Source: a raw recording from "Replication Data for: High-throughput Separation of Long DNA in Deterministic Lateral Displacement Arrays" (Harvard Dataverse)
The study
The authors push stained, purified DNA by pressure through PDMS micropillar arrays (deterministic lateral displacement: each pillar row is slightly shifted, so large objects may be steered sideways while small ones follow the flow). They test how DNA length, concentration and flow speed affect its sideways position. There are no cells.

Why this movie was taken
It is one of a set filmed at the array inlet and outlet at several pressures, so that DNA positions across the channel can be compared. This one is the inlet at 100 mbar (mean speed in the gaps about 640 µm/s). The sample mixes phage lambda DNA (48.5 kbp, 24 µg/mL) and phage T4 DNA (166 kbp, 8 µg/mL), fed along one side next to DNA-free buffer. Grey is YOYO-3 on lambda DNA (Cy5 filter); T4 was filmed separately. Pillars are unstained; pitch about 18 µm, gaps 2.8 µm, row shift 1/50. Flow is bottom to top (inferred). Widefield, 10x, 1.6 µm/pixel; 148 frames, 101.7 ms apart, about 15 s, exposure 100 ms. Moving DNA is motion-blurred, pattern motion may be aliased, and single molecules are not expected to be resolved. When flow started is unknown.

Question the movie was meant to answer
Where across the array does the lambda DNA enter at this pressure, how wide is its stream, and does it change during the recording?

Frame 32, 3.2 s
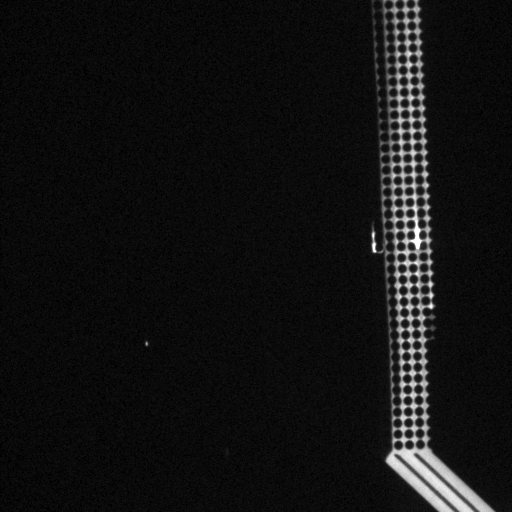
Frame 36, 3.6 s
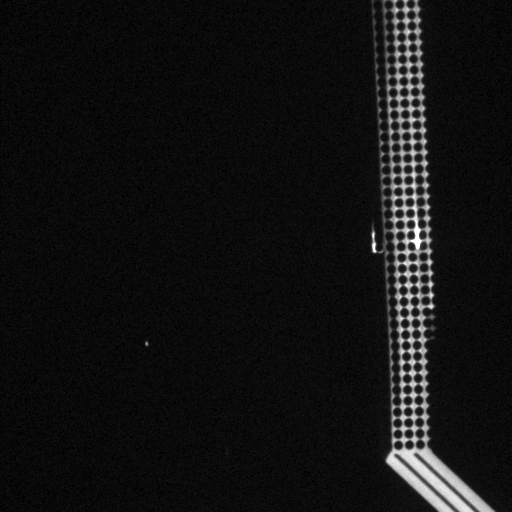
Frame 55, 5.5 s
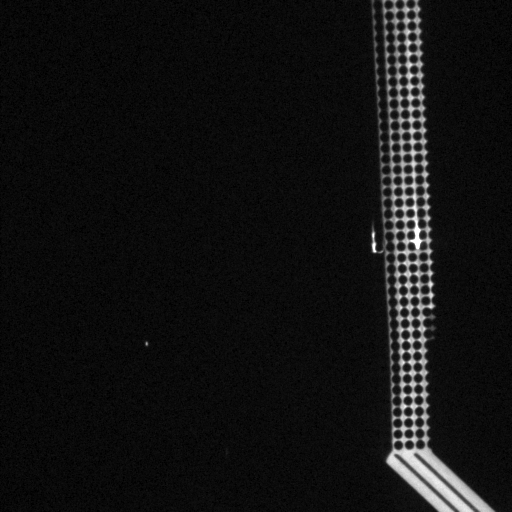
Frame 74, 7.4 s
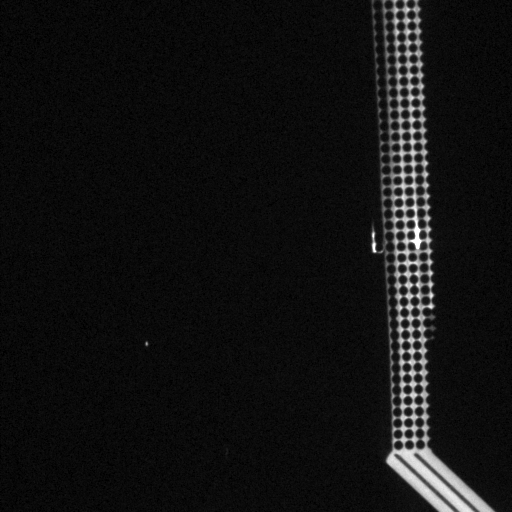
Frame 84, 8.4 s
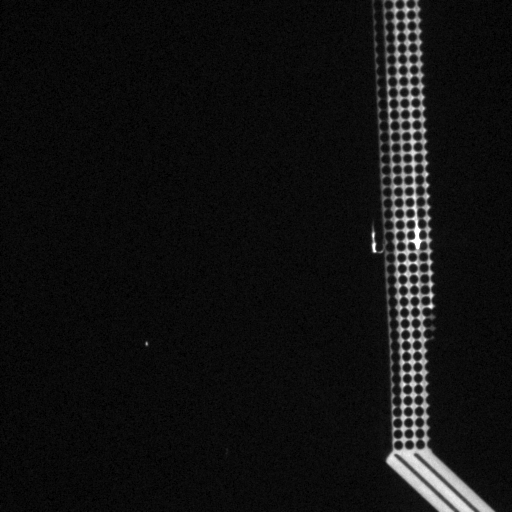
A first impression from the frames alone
Paired lane-to-lane exchange of DNA that arises inside the array and travels more slowly than ordinary patches in those lanes. Seen: at about 3.2 s and again from about 7.3 to 8.4 s, the second lane became poorer in DNA while the third became richer over the same rows. The second event travelled about a dozen rows as a pair at roughly 220 µm/s. Ordinary patches in these lanes move at about 300 and 260 µm/s. Inference: two passive patches in lanes of different speed should slide apart. A pair that stays in register and moves slower than both lanes is better explained by a travelling disturbance or a coupled sideways displacement. Known from other work: concentrated lambda DNA forms elastic waves in pillar arrays, but at higher concentration and much faster flow. If real, this could be a weak precursor of such waves, possibly seeded by the tangles. Only two events were noted, so no periodicity can be claimed.

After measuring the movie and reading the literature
DNA patches form mid-array, then drift apart
In one recording of concentrated virus DNA flowing between tiny pillars, DNA-poor patches in one lane and DNA-rich patches in the next form together partway along the array, then slide apart at each lane's own flow speed instead of travelling on as a slow joint wave.

The first reader's slow, lane-locked pair does not survive measurement. I followed seven exchange-like episodes in this movie from where they form to the top of the frame; in 7 of 7 the second- and third-lane patches drifted apart, by 0.9-4.5 frames, the second lane always faster. That is the reader's own refuting condition. Ridge tracking made event 2 look nearly in register for ten rows, so that impression is understandable but depends on the method. Second-lane patches also move at about 220 µm/s at the birth rows when both events are left out, speeding up to about 370 downstream. From the pillar geometry I estimate about 225 µm/s for DNA carried passively. The rich third-lane patches do run slower than other third-lane patches, which I cannot explain.

The events themselves are real. Around frames 25-40 and 70-85 the second lane dims while the third brightens. Inlet flicker is 0.2% and the image does not drift. Of seven episodes, five are clearly opposite in both lanes and two are not. They form inside the array: absolute fluctuation rises 2.7-fold in the second lane and 6.4-fold in the third, half of the relative rise falling 5-9 rows beyond the tangles. Opposite changes in the two lanes peak there at r=-0.51; none of 55 shifted controls reaches this when all rows and lags are scanned. They are not simultaneous: zero-lag correlation is only -0.14 to -0.19. Weaker exchange remains with both events masked.

The cause is untested. DNA gained by one lane does not match DNA lost by the other, so a direct swap is not shown. Elastic or entanglement fluctuations are plausible, and hold-and-release at snagged DNA, including T4 invisible in this channel, is a serious rival. Weak inlet signals may also be amplified (second lane, r=0.34). The image sums light over depth, so sideways and depth shifts look alike; averaging alone would not create the events, which show in unfiltered plots.

The exchange at this strength repeats in 0 of 4 other movies, with weak hints in 4 of 20 lane pairs. Fluctuations grow downstream in most lanes there, without a visible fourth-lane tangle, but every movie has some snag and those flows are too fast to follow patches.

The source paper, the nearest I opened, already reports an unstable stream for this mixture and blames entanglement and viscoelasticity. Later papers describe waves and left-right switching at higher velocity. What remains new is small: where, at 100 mbar, opposite patches form in adjacent lanes, and that they then drift apart.

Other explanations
1. Slow wave locked across lanes: about 5%. For: event 2 is near-register over 10 rows by ridge tracking; rich L3 patches are slowish. Against: 7 of 7 drift apart, ordinary L2 speed, no dominant frequency.
2. Fluctuations entering from the inlet, revealed or amplified downstream: about 20%. For: L2 at y=260 predicts L2 at y=140 (r=0.34, null 0.26). Against: L3 gives 0.46, -0.14, 0.30, 0.12 from y=190-300 with inconsistent lags; absolute sd grows 2.7-fold in L2 and 6.4-fold in L3.
3. Hold-and-release at snagged DNA, including T4 invisible in this channel: about 35%, as a cause overlapping the best explanation. For: births lie just past tangles; budgets do not close. Against: visible tangles are static; growth also occurs in movies where no L4 tangle is seen. Untested: every movie has some snag.
4. Illumination, drift or focus: under 2%.
5. Processing or averaging: under 5%. Lanes are averaged over 7 x 11 pixels and high-passed, which can add opposite lobes in time within one lane, but the events also show without high-pass and in median-subtracted images. All rows and all 148 frames were used. The image sums light over depth, so sideways and depth shifts cannot be told apart. 100 ms exposures blur each patch by 1-2 rows; patches last 5-10 frames, so aliasing is unlikely.

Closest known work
Nearest opened: PMC9611613 (source). Same: device, mixture, unsteady stream, blamed on elasticity and entanglement. Left as new: at 100 mbar (0.64 mm/s), opposite patches in two adjacent lanes, birth rows inside the array, and their drifting apart.
PMC10893274 (opened, passages): elastic dynamics by array geometry, left-right flow switching behind pillars. Its Figure 1 caption puts vertical stripes at low velocity down to sample concentration fluctuations plus viscoelastic focusing in inlet channels. Differs: flow at higher velocity; no two-lane exchange in a sorting array.
PMC10603618 (opened, passages): lambda DNA at 400 µg/mL, triangular pillars, ordered waves; instabilities from De about 46-230. Differs: far more concentrated, vortices, ordered waves.
PMC5827740 (abstract only): viscoelastic fluid changes the sorting critical size; no fluctuations mentioned.
De et al. 2017, 'Lane change in flows through pillared microchannels': seen only as a reference in PMC10893274, not read; by its title a close relative. Search 28 did not return it.

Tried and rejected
Zero-lag L2-L3 anticorrelation, the proposed test, fails by itself (-0.14 to -0.19). Periodicity: no dominant peak. Mass balance of a swap: does not close. Lane-sum variance: 0.86 at y=164 but 0.97-1.28 at y=142 and below, where neighbouring lanes tend to vary together. Upstream prediction from other lanes: for L2 no other lane's predictor makes timing sense (L3 at y=190 gives -0.32 at lag 0, null 0.27). For L3, L5 at y=190 (0.24, null 0.21) and three lagged L2 entries just pass; a few of 40 are expected by chance, and the two lanes share births. L4-L5 are also weakly anticorrelated in the main movie (-0.33, null -0.30). Ridge tracking upstream of y about 200 locks onto noise. Relative sd alone is partly inflated by falling mean brightness downstream in L2, hence the absolute values.

